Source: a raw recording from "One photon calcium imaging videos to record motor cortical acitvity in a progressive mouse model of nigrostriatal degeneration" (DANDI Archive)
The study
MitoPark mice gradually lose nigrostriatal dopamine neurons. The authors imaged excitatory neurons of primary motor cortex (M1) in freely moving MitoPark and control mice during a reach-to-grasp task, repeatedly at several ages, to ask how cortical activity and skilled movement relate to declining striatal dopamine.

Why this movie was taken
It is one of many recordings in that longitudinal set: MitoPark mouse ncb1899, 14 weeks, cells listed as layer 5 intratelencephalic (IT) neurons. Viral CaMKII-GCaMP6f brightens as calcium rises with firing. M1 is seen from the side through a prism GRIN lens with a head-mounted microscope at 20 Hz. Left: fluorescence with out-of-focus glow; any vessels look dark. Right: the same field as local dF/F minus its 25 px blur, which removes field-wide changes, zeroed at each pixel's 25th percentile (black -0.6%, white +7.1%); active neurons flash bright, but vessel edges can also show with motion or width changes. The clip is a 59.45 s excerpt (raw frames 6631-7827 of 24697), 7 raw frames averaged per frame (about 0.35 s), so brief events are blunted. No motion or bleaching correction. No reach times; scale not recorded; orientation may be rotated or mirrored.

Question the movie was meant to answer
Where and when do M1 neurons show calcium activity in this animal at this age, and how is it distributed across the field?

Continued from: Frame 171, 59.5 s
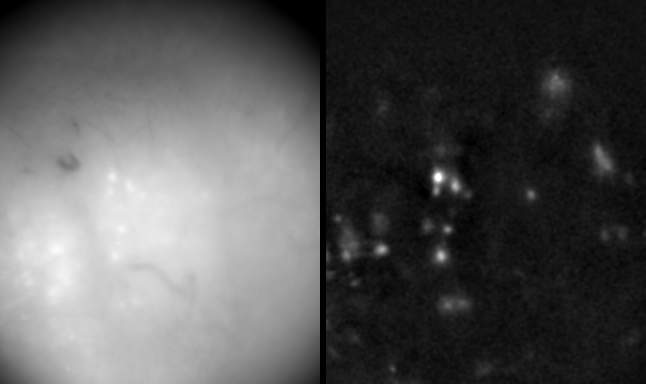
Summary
M1 excitatory neurons fire in changing, sparse subsets. Spikes admit calcium, which GCaMP6f reports in somata and sometimes dendrites. At 0.0 s about two dozen somata were active, strongest in the dense edge group. Dominance moved to mid-field by 7 s and back to other edge neurons by 11.9 s, where parallel processes probably marked apical dendrites. Far-side cells were recruited most at 31-34 s, then faded. Single edge neurons held plateaus for seconds (23-27, 51-54 s), probably through repeated spiking. Another lit its dendrites at 42.7 s, and neighbours joined until about 45.5 s before declining at different rates. From 49 s mid-field neurons shared the strongest activity with edge cells, forming a compact ensemble at 58.1 s that was breaking up by 59.5 s, when the edge and far side gained cells. Layer 5 IT outputs are known to reach cortex and striatum, where dopamine shapes their effect; this movie does not show that step.

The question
Partly answered. Activity appears throughout the clip, concentrated in the edge group (0.0, 11.9, 46.9 s) and mid-field (around 7 and 58-59.5 s), with weaker, intermittent far-side recruitment (0.0, 31-34, 59.5 s). Edge sites are clearly active about 15% of the time, against 9% elsewhere. The dark outer band stays quiet, but poor illumination, low expression or focus could hide cells there. Over the whole clip, onsets in different cells cluster no more than chance, so shared input, suggested for several episodes, is not established here. Local filtering removes field-wide changes, the display ceiling hides peaks, and movement makes onsets less certain near sharpened vessel edges (7.3, 30.1-30.8, and much of 40.6-46.2 s). Averaging blunts brief events. Signals typically halve in 1.3 s, slower than the 0.35 ± 0.30 s reported for virally expressed GCaMP6f (PMC4177405); ongoing spikes, indicator buffering or out-of-focus light could each slow them, so a gradual fall is weak evidence for tapering firing. Nothing here links activity to reaching, age or dopamine loss; that needs behaviour, controls and matched sessions.

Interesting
1. Some neurons seem to be reused with different partners: bright somata occupy the same place at 0.0 and 59.5 s, at 11.9 and 46.9 s, at 3 and 44-49 s, and at 24-29 and 51-55 s. About 40 of 108 active sites have bouts more than 10 s apart. This could mean a recurring core of cells in flexible ensembles. Fairly sure for the brightest cells; overlapping cells could mimic it. Test with motion-corrected source extraction across the full recording.

2. An apical signal falls by half while its soma falls only slightly at 15-16.8 s. In V1 layer 5 neurons, calcium events decay faster in dendrites than in somata, and low-frequency backpropagation attenuates (PMC6974354). Fairly sure of the order there; at 43.7 and 46.9 s saturation hides when the soma began to fall. Test with two-photon soma-dendrite imaging during evoked spike trains.

3. Chance-level clustering here contrasts with one 14-week control clip and this mouse's 20-week clip, where the same shuffle test finds clustered onsets. Different reaching or movement in each minute could explain this, as could tissue motion, so it says nothing yet about disease. Test with reach-aligned, motion-corrected traces across animals.

4. Active somata are spread along the apical axis, and apical processes point toward the dim outer band. The field may therefore span several cortical depths, so activity differences could partly be laminar. This is a guess without scale or known orientation. Test with post hoc histology of the prism face and IT and layer markers.

